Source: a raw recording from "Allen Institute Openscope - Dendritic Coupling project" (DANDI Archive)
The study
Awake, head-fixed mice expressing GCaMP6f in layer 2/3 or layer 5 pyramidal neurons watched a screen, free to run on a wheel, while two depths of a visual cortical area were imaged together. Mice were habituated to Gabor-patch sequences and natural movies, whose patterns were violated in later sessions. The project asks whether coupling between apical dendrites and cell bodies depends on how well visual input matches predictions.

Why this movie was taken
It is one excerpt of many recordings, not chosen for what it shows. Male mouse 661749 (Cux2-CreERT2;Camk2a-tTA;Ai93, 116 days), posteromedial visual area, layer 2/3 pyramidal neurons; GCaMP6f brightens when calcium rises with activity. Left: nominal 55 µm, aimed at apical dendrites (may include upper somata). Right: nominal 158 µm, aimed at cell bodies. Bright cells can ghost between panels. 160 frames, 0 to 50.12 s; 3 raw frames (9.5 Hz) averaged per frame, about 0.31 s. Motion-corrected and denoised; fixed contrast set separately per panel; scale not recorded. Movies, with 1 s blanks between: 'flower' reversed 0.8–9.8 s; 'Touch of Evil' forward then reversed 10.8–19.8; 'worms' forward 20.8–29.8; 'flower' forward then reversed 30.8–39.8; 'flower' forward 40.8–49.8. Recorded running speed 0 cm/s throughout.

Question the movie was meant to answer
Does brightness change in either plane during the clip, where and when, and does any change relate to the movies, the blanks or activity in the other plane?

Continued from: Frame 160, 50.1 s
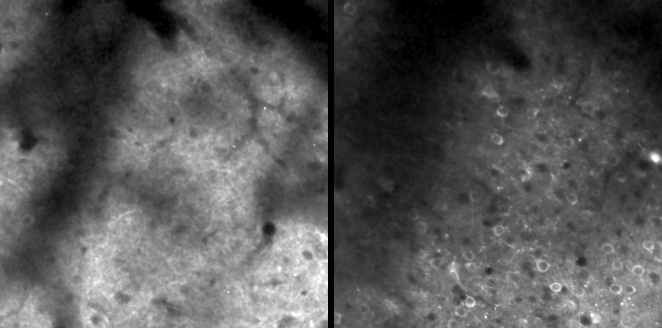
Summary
Layer 2/3 pyramidal neurons combine local and feedback input across their dendrites and spike when driven strongly enough. Spikes or local dendritic events admit calcium, which GCaMP6f reports. In this still mouse, activity was sparse and brief, but several structures returned repeatedly. A deep neuron with its dendrites fired at 11.0 s. During "Touch of Evil", three somata fired together at 13.2 and 16.1 s, and weakly near 19.5 s; a soma in the shadowed region fired near 12.4 and 18.4 s; a lower-edge soma brightened strongly at 19.5–19.9 s. A superficial dendrite flashed at 26.5 s. In the blank at 30.6 s, the filled edge neuron loaded its dendrites with calcium, then cleared them before its body. A shallow fork, shallow lower-edge neurites and a deep neurite fired together at 21.4, 31.5, 38.5 and 44.1 s. An upper soma fired at 5.4 and 48.2 s. Most ring somata held a steady baseline.

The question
Yes for brightness, and partly for its cause. Brightness changes in both planes, in small, scattered structures, mostly for one to two seconds. No boundary recruits the population. Yet a deep patch brightens in five of the six blanks, a shallow lower-edge spot in all six and a straight shallow dendrite clearly in three or four, with little comparable activity between; a shallow side-edge neurite fires at three clip ends. A second group, in both planes, fires once per "flower" clip (3.5–4.4, 36.6–37.2 and 46.6–47.0 s), and the purely forward and reversed clips agree on the point in the movie. Clip onset has no reliable effect: the fork group follows two onsets but also fires mid-clip twice. Across planes, the fork and its deep neurite match (correlation 0.86), as do lower-corner shallow neurites and a rod-shaped deep dendrite (0.94), without ghosts at the opposite spots. One neuron for each pair is likely, shared drive possible. Whether reversal changes coupling is untested.

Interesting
1. Some neurites seem locked to the screen going blank. The repeats are regular, so I am fairly confident of the timing, less of the cause: offset, anticipation of a 9 s clip or an eye movement could each do it. Clips of random length with pupil tracking would separate these.

2. Shallow and deep dendrites fire as matched pairs, while no cell body is seen to join. I think each pair is one neuron. A structural stack tracing the branches, or sparse labelling, would decide, and would then allow coupling to be compared between expected and reversed clips.

3. The shadow soma's two bouts lie almost symmetrically about the middle of "Touch of Evil" (15.3 s), as one feature replayed in reverse would, whereas the trio's bouts do not. Confidence is low with one presentation. Exact reversal time and repeats would test it.

4. The filled edge cell is bright at rest yet bursts at 30.6 s. Excitability is fairly certain, the cause of filling is not; a nuclear stain and longer recording without clipping could test expression and health.

